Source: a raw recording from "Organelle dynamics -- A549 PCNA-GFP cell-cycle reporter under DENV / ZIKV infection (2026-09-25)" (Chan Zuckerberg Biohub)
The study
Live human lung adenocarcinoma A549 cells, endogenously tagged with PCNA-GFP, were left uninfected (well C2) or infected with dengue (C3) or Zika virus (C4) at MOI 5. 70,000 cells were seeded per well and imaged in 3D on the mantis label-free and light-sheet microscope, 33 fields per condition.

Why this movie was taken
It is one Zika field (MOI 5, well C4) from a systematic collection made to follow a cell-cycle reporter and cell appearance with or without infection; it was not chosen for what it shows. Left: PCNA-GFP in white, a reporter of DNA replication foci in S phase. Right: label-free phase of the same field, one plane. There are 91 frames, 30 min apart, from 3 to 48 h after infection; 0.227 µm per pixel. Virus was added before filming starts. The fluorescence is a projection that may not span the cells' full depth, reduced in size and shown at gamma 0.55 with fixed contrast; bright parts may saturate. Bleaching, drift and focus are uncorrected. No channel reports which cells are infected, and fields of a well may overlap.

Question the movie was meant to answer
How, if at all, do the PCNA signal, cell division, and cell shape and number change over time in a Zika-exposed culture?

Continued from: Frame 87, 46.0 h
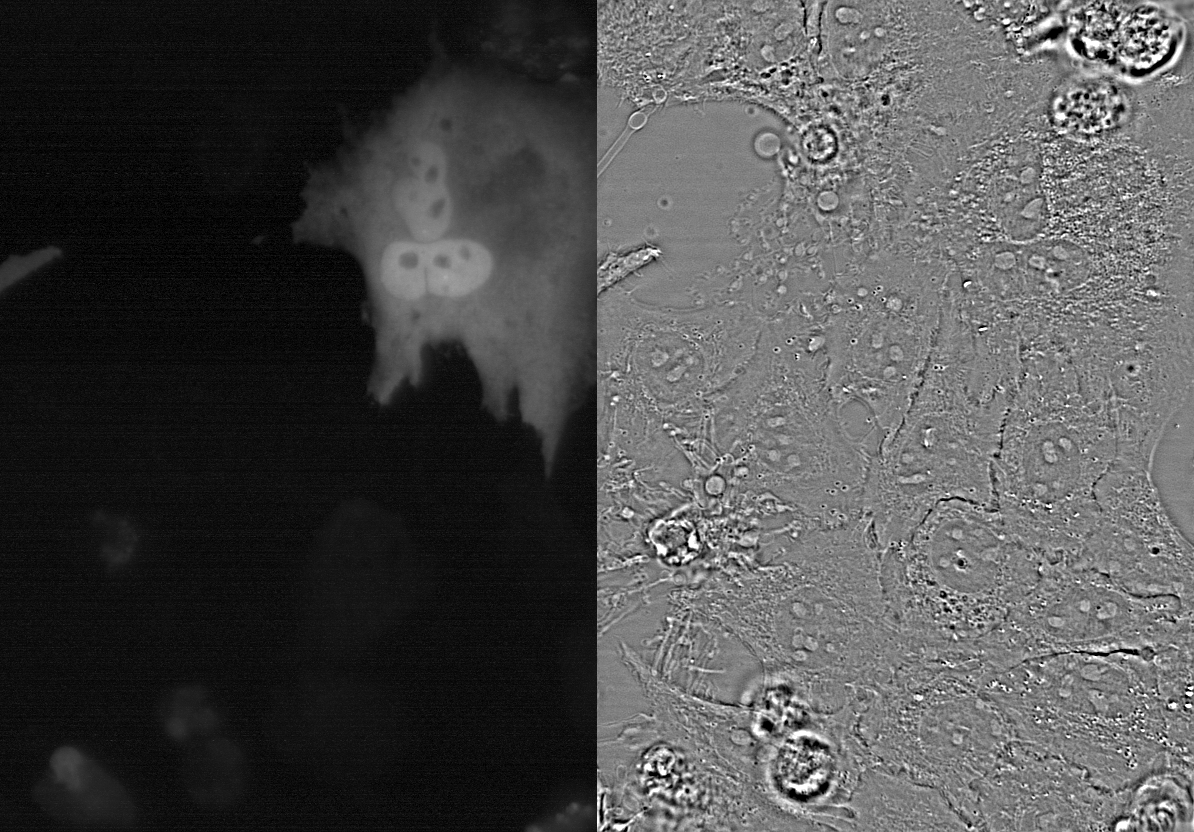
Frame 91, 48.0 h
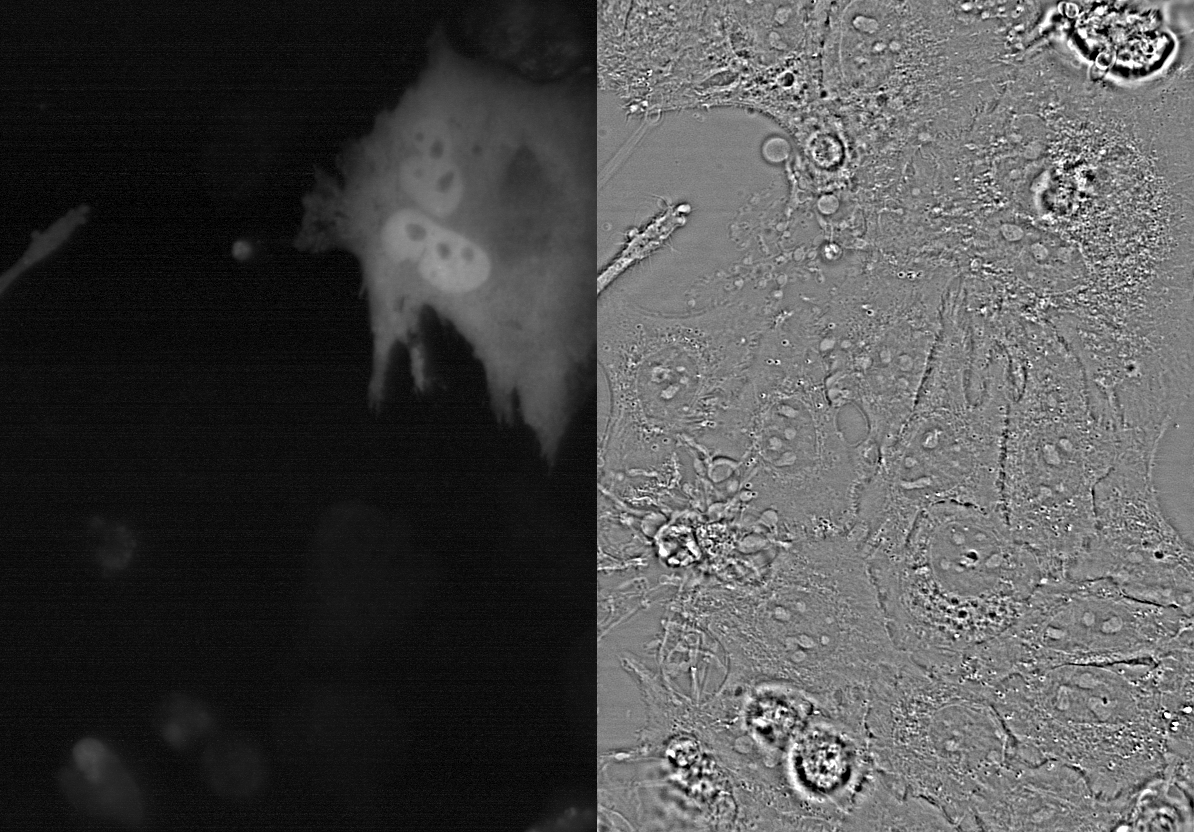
The culture ends with living cells still motile and no new mitosis or collapse in these two hours. The multinucleate cell's paired lower nuclei pivot between 47.0 and 48.0 h, keeping smooth PCNA without S-phase foci. Its lateral margin extends briefly at 46.5 h, retracts and frays, while its trailing processes thin. By 48.0 h a small PCNA-GFP-containing, refractile sphere lies just outside, perhaps a shed bleb or drifting debris.

A granular corpse beside this cell shifts over it between 47.0 and 48.0 h. It leaves no matching hole in the PCNA signal, so it is probably riding the surface rather than engulfed. The PCNA-poor zone persists. The labelled process in the bare gap forks at 47.0 h, then resolves into a thin, slightly longer protrusion.

Across the movie, divisions occurred in PCNA-poor cells and recurred until about 40 h, while deaths clustered after 30 h. Late Zika toxicity fits, but needs infection labelling and the uninfected well.

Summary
This loosely joined A549 sheet repeatedly replaced and lost cells. Dividing cells contracted, kept retraction fibres, split and re-adhered within a few hours, while neighbours closed most of the gaps. I count about fourteen probable divisions: six at about 4–15.5 h, none from 16 to 26.5 h, six at 27–31.5 h and two at 39–40.5 h. All were in cells with little or no detectable PCNA-GFP.

Death was first evident at 19.5 h, when a cell collapsed into blebs without respreading. Six more probable deaths followed between about 30 and 43 h, including two PCNA-labelled cells whose nuclear signal condensed or faded. Neighbouring cells narrowed the bare gap through 32.5 h, but by 48 h corpses and vesicles lay over a more disrupted sheet.

The multinucleate cell survived throughout, ruffling, retracting and turning its nuclei, without dividing. Labelled nuclei kept smooth PCNA and never showed an S-phase pattern.

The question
Partly answered. Cells in this Zika-exposed culture kept dividing until about 40 h, and death became frequent after 30 h. Divisions added cells, as the more crowded sheet at 20.5 and 32.5 h suggests, but crossing of the field's borders prevents a reliable net count. Cell shape changed through migration, mitotic rounding and collapse. PCNA showed no S-phase cycle in the few labelled nuclei: their fine granularity stayed low in every frame, while the same measure rose about fourfold higher in replicating nuclei of three uninfected fields. Labelled cells became scarcer through death or departure. Overall dimming could include bleaching.

The sampled frames of three uninfected fields end dense, with labelled cells cycling and very few corpses, while another Zika field of this well is littered with corpses from about 27 h. Late death is therefore probably linked to infection, and in other work A549 cells succumb to apoptosis about 48 h after high-MOI Zika infection [PMC7349056]. Without an infection marker no single death can be assigned to the virus, and one well per condition is not a replicate.

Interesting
1. Division and visible PCNA-GFP were separated: dividing cells lacked clear reporter, while labelled cells neither divided nor formed foci. This is not general, since labelled cells pass through S-phase foci and mitosis both in uninfected fields and in another field of the same Zika well. The labelled cells here may be slow-cycling or arrested, and endogenous PCNA is known to fall on cell-cycle exit [PMC5464964]; the PCNA-poor cells, which plainly cycle, are more likely untagged or silenced. I am confident of the pattern here, but not of a cause. EdU pulses, PCNA antibody and genotyping of sorted cells would test it.

2. A vacuole beside the multinucleate cell's nuclei excluded PCNA from about 32.5 h and lasted until about 44 h; a broader PCNA-poor zone of about 100 µm², over granular cytoplasm, followed by 46 h and persisted at 48 h. These may be different things: a fluid-filled compartment, then crowded organelles or virus-remodelled ER. A viral origin is speculative. Staining for dsRNA, Zika NS3, ER and lysosomes, then electron microscopy, would distinguish them.

3. Divisions came in waves about a day apart: 4–10 and 14.5–15.5 h, then 27–31.5 and 39–40 h, the last in the area of the 14.5–15.5 h divisions, where a nearby cell died instead. Daughters may have re-entered mitosis after one cycle, with one failing, which would mean many cells completed a full cycle after exposure. Confidence is low because lineage was not traced. Histone and caspase reporters with an infection marker would test this.

